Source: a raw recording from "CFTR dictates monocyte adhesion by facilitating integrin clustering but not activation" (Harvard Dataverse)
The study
The authors ask how CFTR, the channel mutated in cystic fibrosis, bears on monocyte adhesion and on integrins. Flow-chamber recordings were made on three days, with or without the chemokine CCL2 and with 0, 10 or 50 uM CFTR inhibitor.

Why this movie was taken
It is one of many fields recorded to compare monocyte behaviour under flow between conditions. This one has CCL2 and no inhibitor; no addition during the movie is recorded. 'Adherence' names the assay, not what each cell does. The paper describes a coating of P-selectin and ICAM-1; the cells' source is not recorded for this assay. Single panel, transmitted light with DIC-like relief; nothing is fluorescent and integrins are not labelled, so their clustering and activation cannot be seen. Dark bands at top and bottom appear to be channel walls. Flow is inferred to run right to left; shear stress and time since flow began are unknown. 512 x 512 px, about 0.97 um per pixel (inferred); 30 raw frames, 0.1 s apart (inferred), 0 to 2.9 s, fixed contrast, no registration or shading correction. So short a clip cannot show slow changes, and cell density differs between fields.

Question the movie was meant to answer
How do monocytes in this field behave under flow with CCL2 and no CFTR inhibitor, and which, if any, change position during the recording?

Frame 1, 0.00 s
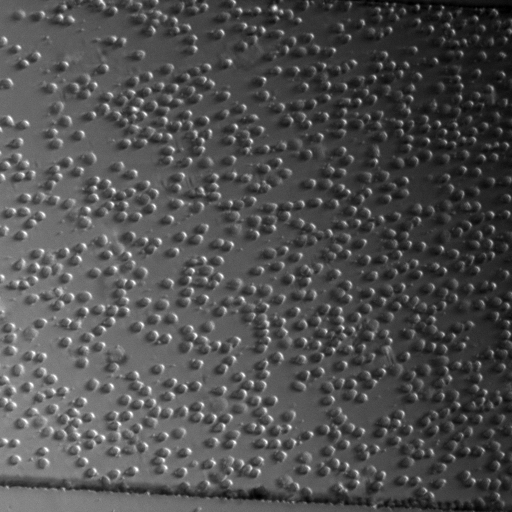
Monocytes are being captured here on a flow-chamber floor that stands in for inflamed vessel wall. In a vessel, P-selectin forms short-lived bonds with PSGL-1 on the monocyte, slowing the cell into rolling. CCL2 signals through CCR2 to switch β2 integrins, mainly LFA-1 and Mac-1, to high affinity, and these grip ICAM-1 so that the cell arrests. Flow pulls against every bond, so each cell's movement reflects the balance between drag and adhesion. The study asks whether CFTR influences this step; with CCL2 present and the channel uninhibited, this field is an uninhibited reference for the inhibitor conditions.

Hundreds of monocytes already occupy the floor, so much of the accumulation preceded the recording. Most are compact and round, roughly 10 µm across, singly or in short chains and clusters, with no obvious broad spreading. That suits cells that are rolling, newly arrested or merely settled, and a still image cannot separate these. The chains could form if held cells snag passing ones, though crowding alone might produce them. A few paler, blurred cells probably lie above the focal plane or are flattened or damaged. Whether cells hold position over the next three seconds will be the first real test of their attachment.

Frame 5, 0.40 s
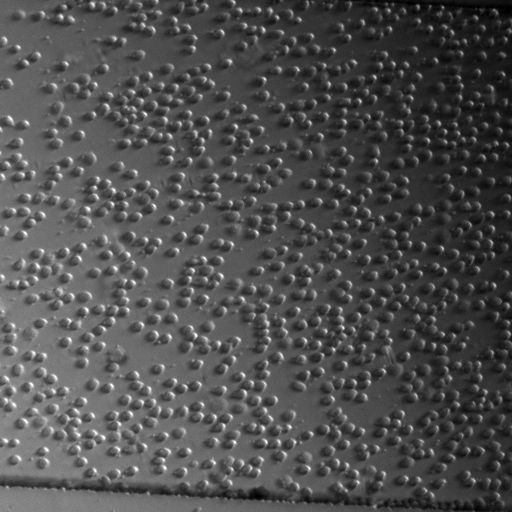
Nearly all the monocytes hold their places, so over this 0.4 s adhesion is balancing the drag on them. Most have shifted by less than 0.1 µm. This weakens the idea that most were rolling quickly, but rolling below about 1 µm/s, brief pauses and integrin-mediated arrest are still possible.

A few cells do move, in bursts that end against neighbours. Near the upper channel wall, two monocytes jump about a cell diameter or more within the first 0.1 s and stop beside held cells, fast enough that they may have been briefly free of bonds. In the central-left part of the field, another slips about 6 µm in the inferred flow direction between 0.1 and 0.3 s, then stays still. That is some 30 µm/s, so transient P-selectin–PSGL-1 bonds or contacts with the held cells may be braking it. In the dense cluster upstream of the sparse left side, a bright overlap between cells resolves into separate outlines, as if a cell riding on its neighbours settled or slid between them. Held monocytes may therefore catch or slow passing ones, though crowding could do this without specific adhesion.

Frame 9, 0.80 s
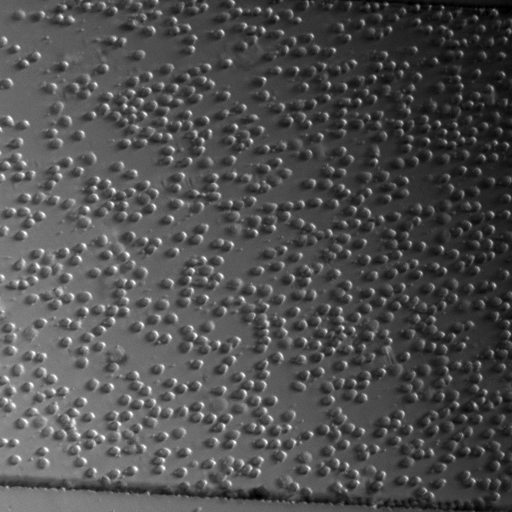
Most monocytes remain held against flow, which extends the test of attachment to 0.8 s. A cell rolling steadily at even 1 µm/s would by now have moved 0.8 µm, and nearly all the held cells have moved less than half that. Firm β2 integrin–ICAM-1 arrest would explain this, but a pause on selectin bonds, or rolling well below 1 µm/s, would still look much the same.

The clearest change is in a small cluster toward the lower channel wall, near the downstream end. Its cells keep their arrangement until about 0.5–0.6 s. Then one monocyte on its upstream side slides onto its neighbours, moving about 6 µm by 0.8 s, and their outlines partly merge while the surrounding cells stay put. The cell was already part of the cluster, so a loosely held member gave way; no cell arrives from outside. Contact between cells may be slowing it, whether by adhesion or simple obstruction. Near the upper wall, two touching monocytes also start to override each other after 0.7 s. Such scattered events cannot be credited to CCL2 or CFTR activity.

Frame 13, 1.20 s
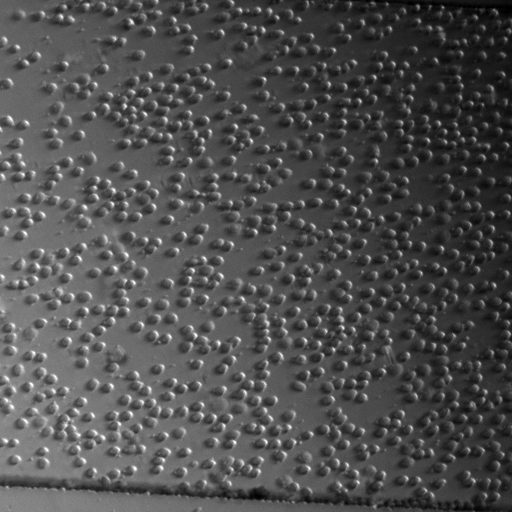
The attached monocytes still resist the drag almost everywhere, and after 1.2 s most remain beside the same neighbours. Nearly all the held cells have shifted by less than about 0.3 µm, so even rolling at 0.3 µm/s is unlikely for them. This looks increasingly like arrest, although a long pause on selectin bonds remains possible.

The cluster toward the lower channel wall keeps changing. The overlapping monocyte slides through between its neighbours, covering roughly 9 µm since 0.8 s, and by 1.2 s lies on their downstream side where there had been a gap. The neighbours therefore delayed it rather than lodged it for good. Short-lived bonds could brake a cell this way, but so could simple obstruction.

Other weakly held cells give way as well. In an upstream group near the upper wall, a monocyte that had held until 1.0 s slips about a cell diameter past its neighbours. Farther down on the upstream side, a pair of touching monocytes breaks up after 1.1 s, and the front one moves off as the rear one comes into its place. A push from behind could release a weakly bound cell, although their outlines overlap too much to show it.

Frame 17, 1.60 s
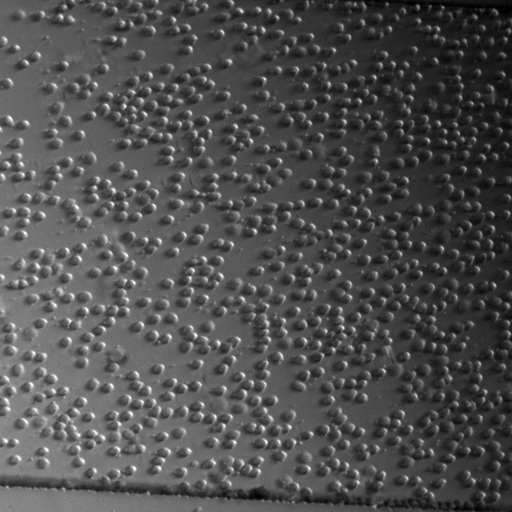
Most monocytes still keep their neighbours after 1.6 s under drag. Nearly all the held cells have moved less than 0.3 µm, so steady rolling above about 0.2 µm/s is excluded for them, and most are arrested or very nearly so. β2 integrin–ICAM-1 bonds strengthened by CCL2 signalling could hold them this way, but this movie cannot show which bonds do.

Several cells give way, most clearly one in the left-centre of the field. This monocyte had rested against a held neighbour. Between 1.2 and 1.4 s it slides about 6 µm downstream, at roughly 30 µm/s, and then slows to a few micrometres per second on meeting the next held cell, so that by 1.6 s it bridges the two as a short chain. Its edge can be followed throughout, so it slid rather than settled from above the focal plane. Chains can form this way, with transient selectin bonds or plain obstruction as the brake. In the upper upstream part of the field, another monocyte, just separated from a touching partner, moves past held cells at about 20 µm/s, which again suggests a cell slowed but not stopped by brief contacts.

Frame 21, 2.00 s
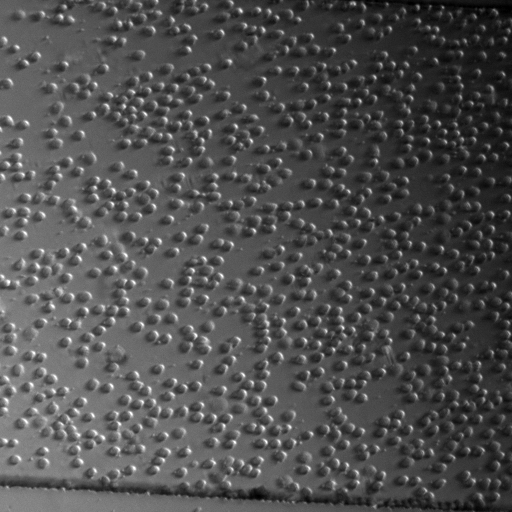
Most monocytes stay anchored, now through 2 s of drag, but two more chains lose a link, so attachment differs even between touching neighbours. In the small cluster left of centre in the lower half of the field, the cells keep their places until about 1.8 s. By 1.9 s one outline is smeared, and by 2.0 s a monocyte overlaps the neighbour just downstream, leaving a gap where it had sat. Probably its bonds failed abruptly and flow carried it about one cell diameter in 0.1–0.2 s, before its neighbour slowed it. That is far faster than the creep allowed for the rest, and a knock from a passing cell could also have dislodged it.

At the field's downstream edge, a gap similarly opens in a chain by 1.9 s while outlines shift downstream. This hold-then-slip pattern fits sudden loss of weak selectin or cell–cell bonds, although friction or obstruction alone could produce it. The held neighbours suggest stronger attachment, plausibly through integrins.

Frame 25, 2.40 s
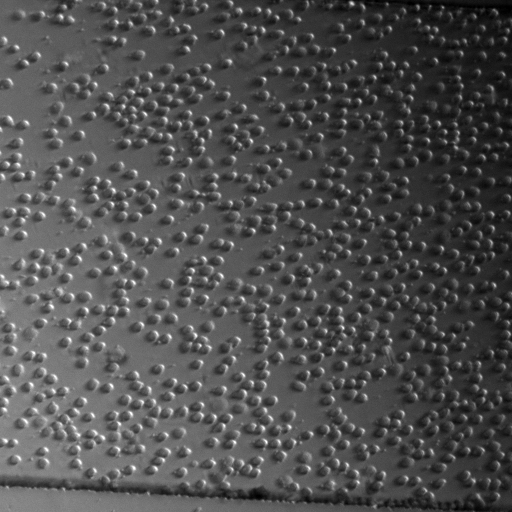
The monocyte that broke loose just before 2 s, in the small cluster left of centre, now seems to have been caught again by its neighbours. At 2.0 s it still overlaps the cell downstream of it. By 2.1–2.2 s the merged outline resolves into separate cells, with one lying in the narrow space between two held monocytes, and the cluster then keeps this arrangement to 2.4 s. Probably the loose cell slid less than a diameter in this second step and lodged there, perhaps dropping back to the floor from on top of its neighbour. Its stop is as brief as its slip, so new selectin bonds, cell–cell contact or simple wedging could hold it. Integrin arrest cannot be claimed from 0.2 s of stillness.

In the upper upstream part of the field, a monocyte that has been working its way past held cells since about 1.2 s keeps moving. Between 2.2 and 2.3 s a second cell there, until then nearly still, slips into line beneath two held ones, and by 2.4 s the cells form a short column across the flow. The second cell may have been loosened by the passing one, or its own bonds may simply have failed. Nearly all the other monocytes have shifted by less than 0.3 µm in 2.4 s, which leaves little room for steady rolling above about 0.1 µm/s.

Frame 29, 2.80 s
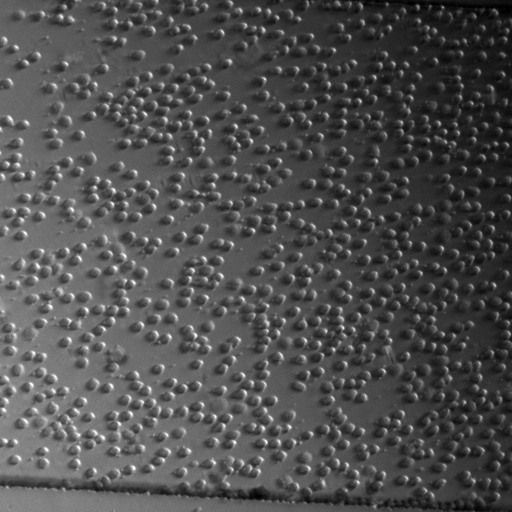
The short column of monocytes across the flow, in the upper upstream part of the field, gives way only a few tenths of a second after it formed. It had taken shape by 2.3–2.4 s, when two mobile cells came up against held neighbours. By 2.6–2.7 s the lower outlines crowd together and move downstream while the upper, held cells stay put, and at 2.8 s they form an irregular cluster with another outline displaced farther downstream. Probably the two weakly bound cells jammed briefly and then broke through, shifting a neighbour as they went. Touching cells may pass drag to one another, so one failing bond could loosen the next. The quick stop could be new selectin bonds or plain obstruction.

Near the upper channel wall, a monocyte that had been creeping past a still partner at 2–3 µm/s jumps about 6 µm between 2.6 and 2.8 s, a stop-start motion that suits selectin bonds failing and re-forming. Elsewhere, most monocytes have now resisted flow for 2.8 s with less than 0.15 µm of movement, so they are arrested rather than rolling slowly. CCL2-primed integrins could explain that hold, but neither this mechanism nor any CFTR effect can be tested without the other conditions.

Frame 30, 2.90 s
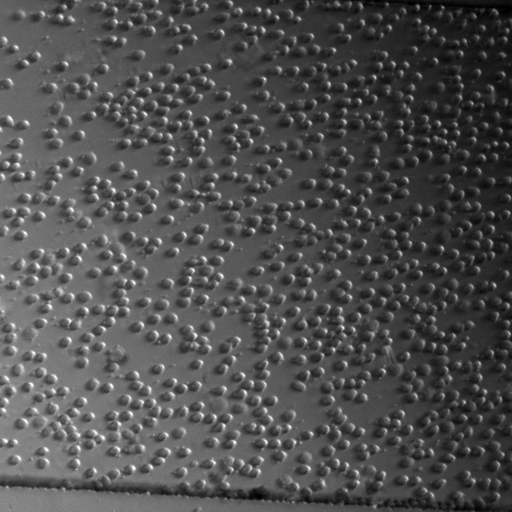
Nearly all the monocytes stay put in this last 0.1 s, and the column that gave way before 2.8 s stays an irregular cluster. Two cells still move. At the upstream end of the lower channel wall, a monocyte that had overlapped a wall-side neighbour comes free and lies up to a diameter downstream of it, and left of centre near the same wall another advances just over 1 µm from its stationary partner. Weak bonds are therefore still failing at the end of the recording.

Over the whole 2.9 s, more than nine in ten cells resist flow, and most of these move less than 0.15 µm, while about one in twenty, mostly within chains and clusters, moves downstream by a micrometre to a few cell diameters and is slowed or stopped by neighbours. That suits an arrested population with a weakly bound minority. CCL2-primed integrins on ICAM-1 could provide the firm hold and selectin bonds the weak one, but the movie does not report either, and simple obstruction could also stop the moving cells. Whether CFTR activity matters requires the inhibitor fields.

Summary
In this vessel-wall model, P-selectin bonds can slow monocytes into rolling, while CCL2 can activate β2 integrins (shown on human monocytes, PMC13685610) that grip ICAM-1 and arrest them. The movie shows the mechanical result, not the molecules. More than nine in ten monocytes hold their places against drag from 0 to 2.9 s, most of them to within about 0.15 µm. That is under 0.1 µm/s, so they are arrested rather than rolling slowly.

About one in twenty moves downstream, mainly within clusters: by 0.4 s near the upper wall and in the central-left area, at 0.6–1.2 s toward the lower wall, at 1.2–1.6 s in a left-centre chain, at 1.8–2.2 s in a small cluster in the lower half and at the downstream edge, and from 1.2 to 2.8 s in an upper upstream group. There a moving cell and a neighbour briefly jam into a column at 2.3–2.4 s and then break through. Neighbours probably slow or catch these cells, though overlap makes some identities uncertain. The left-centre cell seen bridging two held cells at 1.6 s later draws away from the upstream one but still touches the downstream one.

Movement is stop-start: cells hold, slip at about 10–40 µm/s or more for a few tenths of a second, and slow or stop again. Bond type remains unknown.

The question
Answered for this field. With CCL2 and no inhibitor, nearly all monocytes stay put, as 0.00, 1.60 and 2.90 s show together, while a minority move downstream. Two are easy to follow: one near the lower wall, left of centre, moves away from a stationary partner, and another near the upper wall slides past its neighbour. They travel roughly 12 and 13 µm between 0.00 and 2.90 s, about 4–5 µm/s on average, with pauses. Cluster rearrangements show at 0.80, 1.60, 2.40 and 2.90 s.

This field is unusually crowded and still. In two other CCL2 fields from the same day, about 17% and 32% of cells moved at least 1 µm in 2.9 s, against about 6% here. In two fields without CCL2 about nine in ten did, mostly at 1.5–2 µm/s, and in one field with CCL2 and 50 µM inhibitor about eight in ten. That agrees with CCL2 promoting arrest and with the inhibitor opposing it, but these are single short fields of different cell density, and the comparison cannot name the bonds.

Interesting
1. The two easiest movers cover more ground per second after 2.4 s: the upper one jumps about 6 µm between 2.6 and 2.8 s, and the lower one quickens to about 10 µm/s. This could be stop-start rolling as selectin bonds form and fail, or progressive loosening. The movement is clear, but two cells cannot show a trend. Longer tracking, with and without P-selectin- or integrin-blocking antibodies, would test it.

2. Many monocytes sit in oblique chains, and slipping cells often stop against neighbours. Held cells may capture others, perhaps through L-selectin–PSGL-1, or merely obstruct them. The chains are clear, but their cause is not. Filming accumulation from the start, at several cell densities and with L-selectin blocked, would separate these.

3. The firm hold need not come from CCL2 alone. In neutrophils, P-selectin binding itself activates β2 integrins near the bound PSGL-1 in under a second (PMC9692129). Whether that helps hold these monocytes is a guess; adding a CCR2 blocker on the same coating would test it.

